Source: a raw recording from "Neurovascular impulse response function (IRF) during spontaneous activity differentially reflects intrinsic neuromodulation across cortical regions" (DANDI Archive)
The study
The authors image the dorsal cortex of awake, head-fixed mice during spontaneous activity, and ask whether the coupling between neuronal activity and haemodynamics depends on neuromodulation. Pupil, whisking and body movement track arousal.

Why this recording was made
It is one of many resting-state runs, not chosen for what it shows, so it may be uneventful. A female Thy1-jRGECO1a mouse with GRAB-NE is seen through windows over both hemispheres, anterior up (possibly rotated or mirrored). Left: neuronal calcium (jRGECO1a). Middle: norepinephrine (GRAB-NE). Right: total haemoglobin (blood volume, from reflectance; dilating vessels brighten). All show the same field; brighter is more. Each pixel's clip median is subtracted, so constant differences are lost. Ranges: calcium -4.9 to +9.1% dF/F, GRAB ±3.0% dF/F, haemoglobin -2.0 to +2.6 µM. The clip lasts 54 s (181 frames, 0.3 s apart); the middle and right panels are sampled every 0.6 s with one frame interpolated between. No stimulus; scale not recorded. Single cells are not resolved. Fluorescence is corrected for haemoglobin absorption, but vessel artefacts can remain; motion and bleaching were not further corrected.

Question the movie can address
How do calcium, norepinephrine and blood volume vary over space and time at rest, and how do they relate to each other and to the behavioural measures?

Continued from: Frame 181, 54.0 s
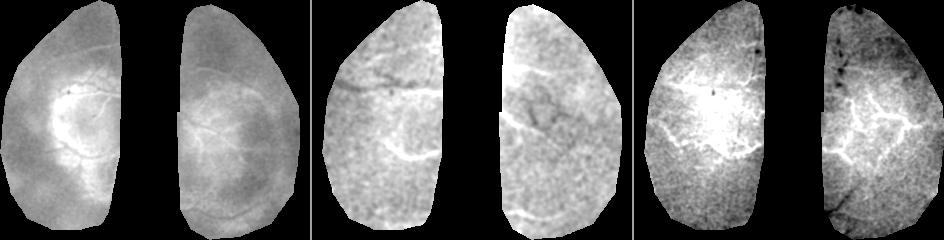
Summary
Excitatory neurons in awake dorsal cortex switch activity between areas, usually in both hemispheres together, probably through shared thalamic or callosal drive. Local blood volume follows about a second later, on top of swings shared by the whole cortex. Calcium alternated throughout between anterolateral, lateral (probably somatosensory), posterior and medial-central (probably limb or trunk sensorimotor) cortex, with either hemisphere able to dominate, as in the unequal lateral bursts at 13.2 and 27.6 s.

Three medial-central bursts lasting about a second or more (from 30.0, 34.5 and 51.9 s) were followed by strong filling of branching vessels at 31.2, 36.6 and 54.0 s. Briefer bursts, such as medial-central at 47.7 s and lateral at 21.9 s, left only slight local filling, and the 46.2 s anterolateral burst left none clear.

GRAB-NE jumped at 35.4 s and stayed raised until about 41.4–43 s, then fluctuated around median, and rose again at 54.0 s. Blood volume rose across the cortex at 30.6 s and fell widely at 39.0–39.6 s. Deep regional neuronal quiet at 49.8 s gave way to a rebound by 50.1 s, which itself collapsed within 0.3 s. The last burst was still under way when the clip ended.

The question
The movie answers this partly. Calcium varied fastest and most regionally. GRAB-NE was almost the same everywhere, while blood volume combined local, delayed filling with cortex-wide swings. Once each hemisphere's mean is removed, blood volume in all eight regions compared followed local calcium by 0.6–1.2 s (correlation 0.5–0.85 at 1.2 s). A second clip from this mouse shows the same lag, so coupling is consistent locally and is often hidden by the shared swings. In other work such global swings track pupil size (PMC4922613).

In the two-second behavioural averages, medial-central calcium rose with whisking and body movement (correlations about 0.8 and 0.7), and GRAB-NE with pupil diameter (about 0.7). These rest on 27 bins of one short clip.

Norepinephrine's role is unresolved. Low blood volume at 39.0–39.6 s during raised GRAB-NE fits constriction, but medial-central vessels still filled at 36.6 s and stayed relatively full to 38.4 s, and blood volume stayed lower than activity predicts after GRAB-NE had fallen. A control sensor blind to norepinephrine varied as much in another mouse, and in one control clip rose nearly 2% with pupil dilation and movement. Sample-to-sample GRAB-NE swings are therefore not evidence of release, and even the sustained rise is only probable evidence. Residual absorption and motion contribute.

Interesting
1. A crescent along the border of one medial-central area repeatedly outlasts or exceeds its core (23.1, 36.0, 43.5, 54.0 s). Body-part subareas, or their borders, may have different timing. I am fairly sure of the pattern, less of its cause, because large vessels cross this border and the haemoglobin correction is imperfect; at 23.1 and 43.5 s, however, it appears without strong local filling. Sensory mapping and two-photon calcium imaging could test it.

2. Medial and lateral cortex sometimes exchange activity within a second (29.1–30.0, 48.0–48.6 s), yet over the whole clip their calcium is weakly positively correlated (about 0.3). The exchanges may be successive visits of a shared drive rather than mutual inhibition. Confidence is low to moderate. Lagged correlations over many runs, followed by silencing one area, would test it.

3. Filling seems to follow summed activity rather than peak activity. In all three sustained bursts the same hemisphere filled more; its peak was not consistently higher, but its summed calcium was larger, and bursts of one or two samples filled vessels least. A fixed difference in vessels between sides could contribute. Confidence is moderate. Optogenetic stimulation of varied duration on each side, with arteriole diameter measured, would test it.

